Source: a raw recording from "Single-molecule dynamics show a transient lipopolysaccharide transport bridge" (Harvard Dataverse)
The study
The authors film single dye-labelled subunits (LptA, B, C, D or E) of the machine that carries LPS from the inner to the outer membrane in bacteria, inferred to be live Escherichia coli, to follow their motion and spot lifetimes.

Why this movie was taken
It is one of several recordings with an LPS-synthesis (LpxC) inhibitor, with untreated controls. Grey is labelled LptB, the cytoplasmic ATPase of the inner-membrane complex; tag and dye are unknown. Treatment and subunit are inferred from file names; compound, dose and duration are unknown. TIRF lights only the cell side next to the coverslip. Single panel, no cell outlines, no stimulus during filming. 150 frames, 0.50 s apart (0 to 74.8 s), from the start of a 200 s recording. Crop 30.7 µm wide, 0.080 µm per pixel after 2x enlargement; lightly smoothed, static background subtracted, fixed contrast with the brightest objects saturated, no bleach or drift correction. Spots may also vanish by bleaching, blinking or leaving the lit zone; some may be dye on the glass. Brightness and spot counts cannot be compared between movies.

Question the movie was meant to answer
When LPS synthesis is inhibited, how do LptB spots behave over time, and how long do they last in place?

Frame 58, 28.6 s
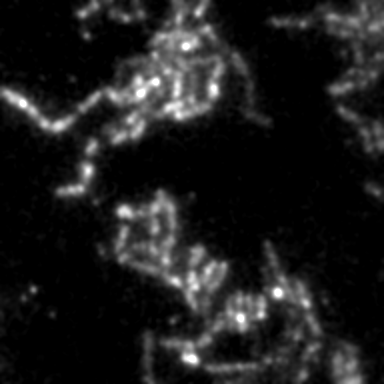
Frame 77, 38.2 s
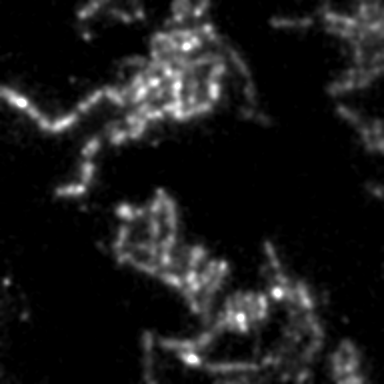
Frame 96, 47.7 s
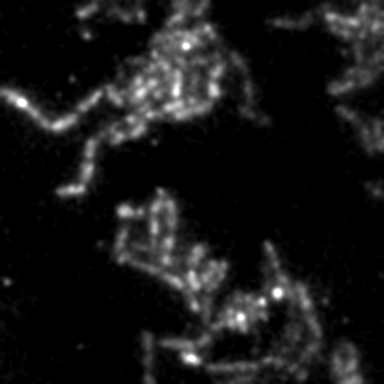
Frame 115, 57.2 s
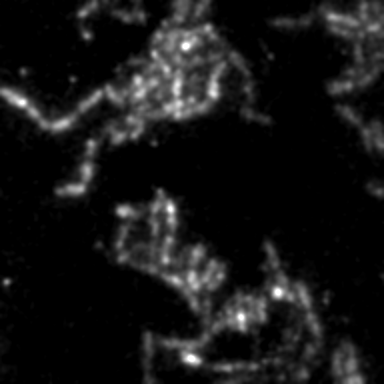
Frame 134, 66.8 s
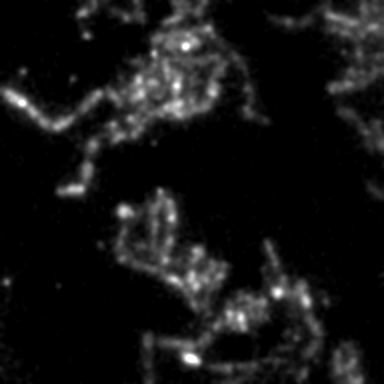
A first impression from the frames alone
A focus gains contrast and resists the bleaching of its surroundings. Early on this site is one of two similar neighbouring patches. From about 27 s it stands alone as a compact point and stays intense to 74.8 s while the cells around it dim. Note 3 records a small true gain near 25-27 s. A fixed set of dyes should bleach like its neighbours, so LptB may be resupplied from an unbleached pool outside the lit zone (inference), which would make it an exchanging cluster rather than an inert aggregate. Display saturation could hide a real decline.

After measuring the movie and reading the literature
One LptB spot brightens once, then fades slowly
One bright spot of a bacterial transport protein faded with its neighbours, gained light about 26 seconds into filming and then faded more slowly than they did, but this single gain is about the size expected from one or a few dye molecules, and its cause was not tested.

LptB is the cytoplasmic ATPase of the inner-membrane part of the LPS transport machine. The proposal was that one LptB focus is refilled with fresh protein. The tests that would settle this, local bleaching and the raw 200 s recording, cannot be run here, and no single-LptB brightness is known. What remains is one gain at one focus.

That gain is real. The focus is clipped in nearly every frame, so I treated clipped pixels as lower limits; simulations with known histories support the fit. The focus drops at 4 s from 316 to 192 units, rises at about 26 s and averages 265 to the end. An almost wholly unclipped ring beside it rises from 58 to 90. Drift, focus change and duplicated frames do not explain it.

The resistance to bleaching is weaker than first described. After the gain the fit gives -6% (-15 to +2%), but the ring gives -17% (-25 to -9%), against -28% for its own patch and -30% for the clump. The focus therefore fades more slowly than its surroundings, but I cannot say it does not fade. Before the gain it faded by 22% (fit) or 12% (ring), and its patch by 27%.

The focus is also a selected case: 2nd of 79 spots for gain, 16th of 72 for later persistence; 2 of 76 show both.

The gain of 70-110 units resembles small off-cell spots, about 30-105 units. If that is one dye, the focus holds about 2-5 dyes and would lose none in 18-50% of cases; with about 7 dyes, 9%. One dye returning from a dark state, or one or a few molecules arriving, is my leading account, about 70%. It is inferred. A 16-frame ramp fits marginally better than a 3-frame rise, which leaves room for an exchanging cluster (about 18%).

A strict survey found 13 of 571 spots in the other five movies, from 4 movies. Of 7 viewed, 2 convinced me, both in one untreated movie. The behaviour is thus not tied to the inhibitor, and how often it occurs is unknown.

Processing matters: clipping, smoothing and enlargement blur the level, and the 75 s excerpt hides what follows. They cannot make a ring of unclipped pixels brighten locally.

The nearest paper opened is on FliN exchange in the flagellar motor. The source paper could not be opened; the record does not mention the event. This is a small, real event with a probably ordinary cause.

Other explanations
Exchanging cluster fed from an unlit pool (about 18%). For: real gain, slower fading, a ramp is allowed; in untreated other5 (263,292) light stays at one point after neighbouring spots come together, which looks like capture (by eye). Against: one gain in 75 s, no repeated rise-and-fall steps, a detectable 17% decline by the annulus.
Static aggregate with longer-lived dyes (about 8%). For: fixed place, slow fading by the annulus before and after, another lasting spot at (22,102). Against: cannot alone produce the gain.
Local movement into brighter TIRF light (about 4%). For: TIRF is depth-sensitive. Against: neighbour 9 px away, background and sharpness do not jump.
Pure display saturation: excluded for the gain; for the hold it matters, because the unsaturated annulus shows more decay than the fit.

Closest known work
Nearest opened: PMC4161238 (passages): FliN exchanges in the E. coli flagellar motor, FRAP recovery constants 45 and 90 s. Same: a membrane machine spot regaining light over tens of seconds. Differs: about 120 copies, deliberate bleaching, averaged traces. Left as new: only one unexplained LptB gain; exchange of LptB is not shown.
PMC5957405 (passages): Tsr polar clusters refill after bleaching, over 30 min.
PMC7536177 (passages): PALM dyes and proteins blink in cycles of seconds and mimic clusters; dye here unknown.
PMC8727689 (passages): LpxC inhibition degrades LptA and LptD; blots, no LptB foci.
PMC10842706: source paper, could not be opened.

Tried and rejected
Free-width single-spot fit: unstable. Locating the early lost light: failed, position uncertain by about 1.4 px, so it is unknown whether the same dye left and returned. Loose gain-and-hold survey: replaced by a strict one plus viewing. Step versus ramp: not decided. My first draft said there was no detectable decay after the gain and that decay before it nearly matched the patch; the annulus contradicts the first and weakens the second.

